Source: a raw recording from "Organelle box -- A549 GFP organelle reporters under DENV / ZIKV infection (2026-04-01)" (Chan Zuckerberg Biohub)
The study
Live human A549 lung adenocarcinoma cells, each well carrying one GFP-tagged organelle marker (SEC61B, TOMM20, EEA1 or CLTA), were filmed in 3D on a spinning-disk confocal, in uninfected, Dengue-virus-infected and Zika-virus-infected wells, two replicate wells each.

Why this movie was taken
It is one of 17 Zika fields with the CLTA marker (wells D5, D6), collected alongside Dengue and uninfected fields; it was not chosen for what it shows. Left panel: GFP-CLTA, marking clathrin-coated vesicles, as a maximum projection that may not span the whole cell depth, gamma 0.7, fixed contrast; the brightest parts can saturate. Right panel: label-free phase of the same field, one plane, reconstructed from brightfield. Four frames, at 0, 6, 12 and 18 h after the first; filming began a few hours after virus was added, exact delay and dose not given. 0.352 µm per pixel, each panel about 210 µm wide. No channel reports which cells are infected. Cells can move, divide or detach unseen between frames; bleaching, drift and focus are uncorrected. Fields of one well may overlap and are not independent replicates.

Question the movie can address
Does the distribution or brightness of the clathrin marker, or the appearance of the cells, change over 18 h in a Zika-exposed well, and how does this compare with the other conditions?

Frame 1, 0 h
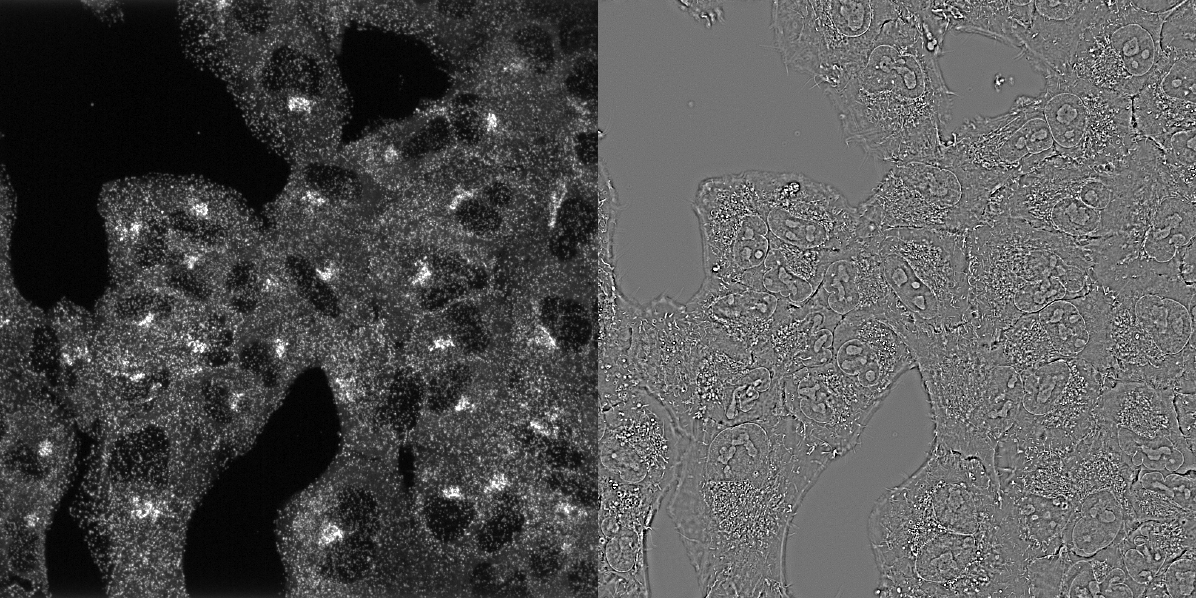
These A549 cells are running normal-looking clathrin traffic at both of its main sites. Clathrin triskelia, whose light chain A carries the GFP, assemble from a cytosolic pool into coats that bud cargo vesicles from the plasma membrane, the trans-Golgi network and endosomes. The many small puncta reaching the cell margins are probably mostly plasma-membrane coated pits and vesicles, mixed with some endosomal coats that a projection cannot separate. The compact bright cluster beside most nuclei fits trans-Golgi and recycling-endosome clathrin, though no Golgi marker confirms it. The haze between puncta is probably unassembled clathrin plus out-of-focus coats, and it falls away over the nuclei.

In other work, Zika virus can enter by clathrin-mediated endocytosis, with caveolae also contributing in glioblastoma cells (PMC7069030), and it replicates on remodelled ER. Because filming began hours after virus was added, much of the first entry has probably passed; the movie mainly probes whether later infection disturbs clathrin's arrangement or the cells' health.

For now the cells form a flat, spread, incomplete sheet that leaves about a fifth of the field bare. Phase shows distinct nucleoli, granular perinuclear cytoplasm and mostly oval nuclei, though a few are already notched. Widespread rounding or blebbing is absent, but that does not mean the cells are uninfected: early infection could look just like this.

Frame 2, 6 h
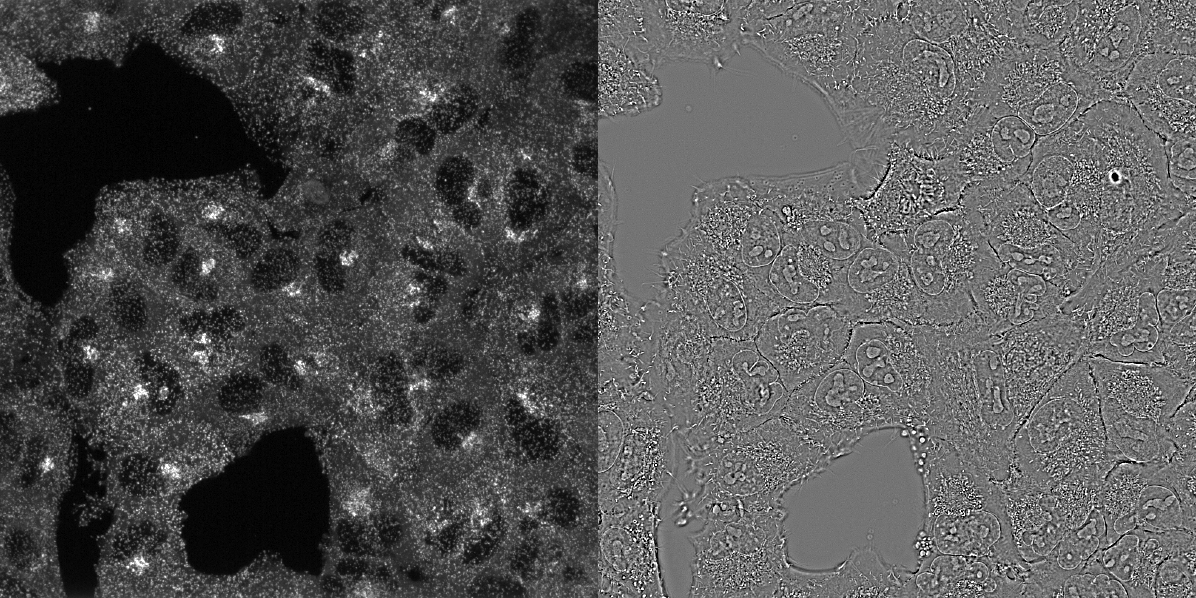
The cells have kept crawling and spreading, cutting the bare area from about 22% to 15% of the field. The opening at the top has filled, the large upper one has shrunk, and neighbours have met across the mouth of the lower channel, enclosing it as a hole. Spreading, migration and perhaps division could all contribute; six-hour gaps hide which. Such work needs adhesion and actin remodelling, so most cells remain vigorous.

Clathrin keeps its two-site layout: puncta still reach the new margins, and most nuclei still have a bright neighbouring cluster. A cluster or two beside the enclosed hole looks loose, but across the field the clusters are as concentrated as at 0 h and only about 13% less bright above their surroundings, with the haze between coats unchanged. So trans-Golgi coats are not dispersing generally.

Phase shows small round vesicles or blebs along one edge of the hole. At the upper gap one cell has pulled in from its neighbours and lost the nuclear outline and perinuclear cluster seen in the cell there at 0 h. It could be stressed, or entering mitosis, when the nuclear envelope breaks down and the Golgi disperses. These are local, and nothing here marks them as Zika effects.

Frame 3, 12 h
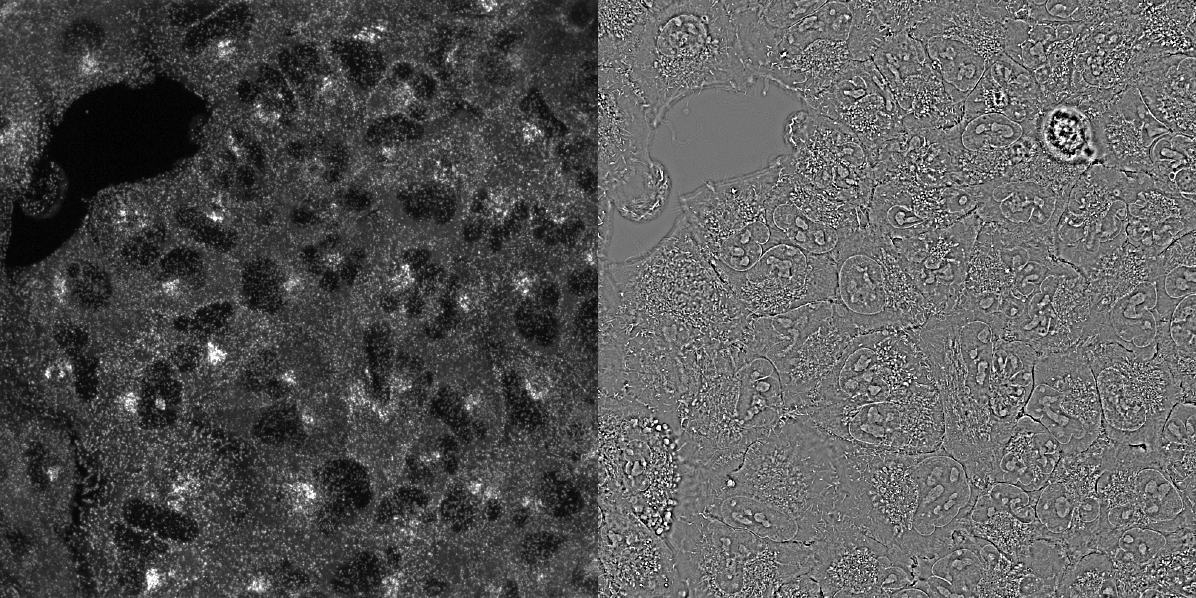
The sheet keeps closing its gaps, leaving only about 5% of the field bare: cells have completely covered the enclosed hole, reduced the left-hand channel to a thin seam, and shrunk the upper opening to a smaller pocket. A curled, ruffle-like margin now projects into that pocket. Most cells therefore still spread and hold their neighbours, probably by actin-driven protrusion, and the blebs that lined the hole are no longer evident.

Clathrin traffic keeps its two sites. Puncta fill the newly covered ground, and one cell retains a cluster within its nuclear outline, perhaps in a nuclear notch. The clusters stay about as concentrated but are roughly a fifth dimmer above their surroundings than at 6 h; less trans-Golgi coat assembly, bleaching or focus could each do this.

Nuclei have changed more visibly. Several are now deeply notched or lobed, with granular cytoplasm sitting in the hollow; crowding or a growing perinuclear organelle mass could press them in.

Two cells stand out in phase. One has rounded up with a small attached bleb, but ordinary puncta continue beneath it and no matching clathrin disc appears, so it probably lies on top of the sheet and may be dying or detaching. Another, beside the seam, is full of coarse vesicles along its edge yet keeps its clathrin cluster, which could be ordinary stress.

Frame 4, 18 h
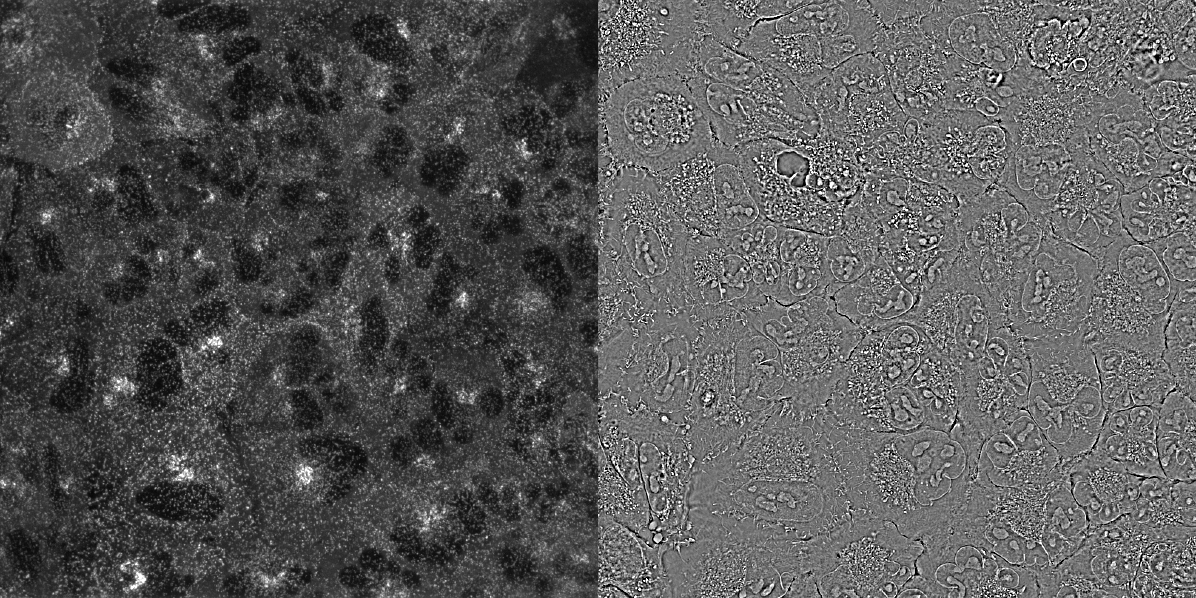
The cells have finished closing the sheet: neighbours have covered the upper opening, leaving only a thin slit at the left, so most still adhere and spread. A broad, rounded cell with a sharp edge and stronger diffuse clathrin signal has appeared in the former gap; it probably crept in from the left edge, where a similarly bright cell lay at 12 h.

Clathrin keeps its puncta and perinuclear clusters. Clusters are about 18% dimmer above their surroundings than at 12 h and puncta are fainter, but the haze between them is steady. Uninfected fields fade in the same way, so this need not be a Zika effect; bleaching, focus or crowding could contribute.

Many nuclei are now kidney-shaped or split into lobes around granular perinuclear cytoplasm. Zika-remodelled ER could press them in, but so could crowding, and uninfected cells show some lobed nuclei too.

In phase, one cell near the closed gap is coarsely vesiculated around a smooth, vacuole-like space about 12 to 15 µm across. It could be a swollen vacuole, or fluid trapped between cells. The rounded cell is no longer where it was, its fate unseen. At the upper right, contracted, coarse-textured cells adjoin a patch that has lost most of its puncta since 12 h, either a dying cell or a low-expressing one that moved in. No sheet-wide collapse has followed.

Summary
Clathrin triskelia assemble from a cytosolic pool into coats that bud cargo vesicles from the plasma membrane, endosomes and trans-Golgi network. At 0 h the A549 cells show this layout as scattered puncta reaching their margins and compact clusters beside most nuclei, probably trans-Golgi and recycling coats. The cells also spread and migrate, perhaps with unseen divisions, to close their sheet: bare area falls from about 22% to 15%, 5% and finally a thin slit at the left.

Puncta occupy the newly covered ground throughout, so clathrin coats persist there. Perinuclear clusters stay about as compact but dim steadily from 6 h, by roughly 40% above their surroundings at 18 h, while the haze between coats does not fall. Nuclei become more notched and lobed from 12 h. Damage is local: blebs line the hole and one cell has contracted at 6 h, one cell has rounded up and another is coarsely vesiculated at 12 h, and a cell with a large vacuole-like space and a few contracted cells appear at 18 h. Most cells remain attached and spread.

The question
The clathrin marker keeps its two-site distribution over 18 h but its brightest structures dim. The comparison with five other fields (two uninfected, two Dengue, one from the other Zika well) gives no clear Zika effect: puncta and clusters fade in all of them. Cluster excess over surroundings falls 42% here and 55% in the other Zika field, against 34% and 22% in uninfected and 38% and 33% in Dengue fields. The Zika falls are larger, but these fields started brighter and end within the uninfected range, and with so few fields this is not evidence of a difference. A fade shared with uninfected cells points to bleaching, focus or crowding rather than infection.

Phase shows the sheet closing here and bare ground shrinking in the uninfected fields too. Coarse vesicles along a cell edge, smooth spaces between cells and a rounded cell also occur uninfected; the most obvious blebbing death among these fields is in one Dengue field at 18 h. Little Zika damage is not surprising so early: in A549 cells a Zika strain lowered sheet impedance only from about 24 h after infection, later at lower dose (PMC9431523). Nothing identifies infected cells, and the delay before filming is unknown, so subtler effects remain possible.

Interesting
1. Many nuclei become kidney-shaped or lobed around granular perinuclear cytoplasm by 12 and 18 h. In other work, Zika replication vesicles and modified ER gather on one side of the nucleus in A549 cells (PMC13288479), and such a mass could press into it. By eye the lobing is commoner here than in two uninfected fields, but those have some lobed nuclei too, an outline measure did not separate them, and this sheet is more crowded. Confidence in a Zika link is low. A DNA stain with double-stranded RNA staining, compared with uninfected wells at equal density, would test it.

2. One cell at 18 h surrounds a smooth space about 12 to 15 µm across, with coarse vesicles. It could be a swollen endosome or macropinosome, virus-related vacuolation, as ER-derived vacuoles have been reported in other Zika-infected cell types (PMC7697661), or trapped fluid, since uninfected cells also enclose smooth spaces between them. The space is clear; its identity is uncertain. Fluid-phase dextran, EEA1 or LAMP1 labelling and frequent 3D imaging could distinguish these.

3. A cluster lies within one cell's nuclear outline at 6 and 12 h, at nearly the same place, so probably the same cell. The trans-Golgi probably occupies a nuclear notch or lies above or below the nucleus; confidence is moderate. Z-stacks with TGN46 and a nuclear-envelope marker would resolve it.

